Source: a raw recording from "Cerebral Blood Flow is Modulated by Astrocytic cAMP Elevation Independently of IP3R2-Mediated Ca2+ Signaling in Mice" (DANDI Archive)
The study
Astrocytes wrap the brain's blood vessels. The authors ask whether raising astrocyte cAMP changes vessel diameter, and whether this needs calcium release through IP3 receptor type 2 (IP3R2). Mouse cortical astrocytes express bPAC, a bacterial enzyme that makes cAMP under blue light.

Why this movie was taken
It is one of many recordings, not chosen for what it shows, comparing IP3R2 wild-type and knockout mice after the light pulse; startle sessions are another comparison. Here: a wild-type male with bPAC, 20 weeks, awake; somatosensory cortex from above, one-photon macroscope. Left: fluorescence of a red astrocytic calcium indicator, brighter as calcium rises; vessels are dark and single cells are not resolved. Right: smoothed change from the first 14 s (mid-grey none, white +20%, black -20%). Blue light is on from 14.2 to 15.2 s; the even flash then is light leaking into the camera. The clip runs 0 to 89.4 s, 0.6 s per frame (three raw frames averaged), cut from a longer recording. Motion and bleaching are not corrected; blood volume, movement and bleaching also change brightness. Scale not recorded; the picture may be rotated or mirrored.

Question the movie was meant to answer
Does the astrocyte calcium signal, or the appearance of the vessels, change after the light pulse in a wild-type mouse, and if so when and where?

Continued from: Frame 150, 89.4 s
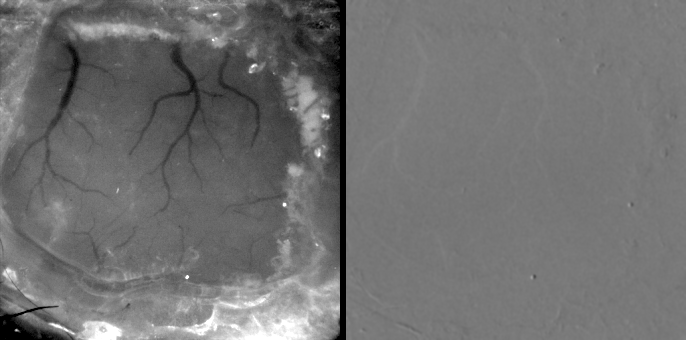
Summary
Astrocytes tile this cortex and wrap its vessels with endfeet, so changes in their cAMP or calcium could alter vascular tone. Until 14 s the astrocytes stay near rest, with a field-wide flicker of about 1% at 4.8 s, when the pial vessels briefly turn lighter. From 14.2 to 15.2 s blue light should drive bPAC to make cAMP, but light leak hides calcium. After the light ends, astrocytes across the middle and lower cortex probably raise calcium together: the glow is about 9% up at 15.6 s, when tissue outside is only 2 to 3% up, and crests near 12% at 16.8 s. It subsides with a brief rebound at 20.4 s and is near rest by 24 s, as cells probably pump calcium away. Smaller rises of 3 to 4% follow near 27.6 and 34.8 s, and weaker ones until about 45 s. Later the signal wavers slightly below baseline, apart from a small rise of the upper cortex at 79 to 82 s. The vessels' contrast fluctuates throughout, darker around 18.6, 24, 30 and 42.6 s and more often lighter from 46 s. The largest trunk keeps its average width within about 2%.

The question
The movie answers partly. The astrocyte signal does change: a broad rise, strongest in the middle and lower cortex, is visible at 15.6 s, about 0.4 s after the light ends, crests at 16.8 s and is mostly gone by 24.0 s. Its onset is hidden by leak. Its cause could be cAMP, arousal from the flash or, in part, light-induced indicator brightening, although in R-GECO1 that fades with a half-life below 1 s [PMC3586699] and here the signal grows after the light. The later rises are not clearly tied to the pulse. Vessel contrast shifts repeatedly in both directions, but shifts of comparable size occur before the light, and neither dilation nor constriction is established. This recording cannot test the need for IP3R2. A knockout recording from the same dataset shows a similar early rise, cresting near 17.4 s, so this rise should not be read as IP3R2 release without group data.

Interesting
First, the early rise has no resolved travelling front and is uneven across the cortex. This could reflect bPAC expression, beam shape or noradrenaline reaching many astrocytes together; in other work a brief air puff raises astrocyte calcium without detectable cAMP [PMC6981284]. I am fairly confident of the pattern, not its cause. Mapping bPAC and the beam, flashing bPAC-negative mice and blocking adrenergic receptors would separate these.

Second, the cortex brightens again near 27.6 and 34.8 s, in the dark. Leak cannot explain this. Rises at about 25 to 29 and 33 to 34 s also appear in three other wild-type recordings from the dataset, so they may be loosely locked to the pulse rather than purely spontaneous. I am moderately sure they include calcium, but slow blood-volume oscillation could contribute. Repeated trials with pupil and locomotion tracking, plus a cAMP sensor and a blood-volume channel, would test it.

Third, the pial vessels lighten as the cortex brightens and darken about 1.2 s later, most clearly in the tree nearest the brighter side. Blood filling that trails activity could do this, but so could scattered glow, and a similar relation exists before the light. The view shifts by a fraction of a pixel at the flash and then barely moves, so sideways movement explains fine paired edges but not these reversals. My confidence in a vascular origin is low to moderate. Diameter measurement with an intravascular dye, and light-only controls because blue light alone can dilate arterioles [PMC5290324], would test it.

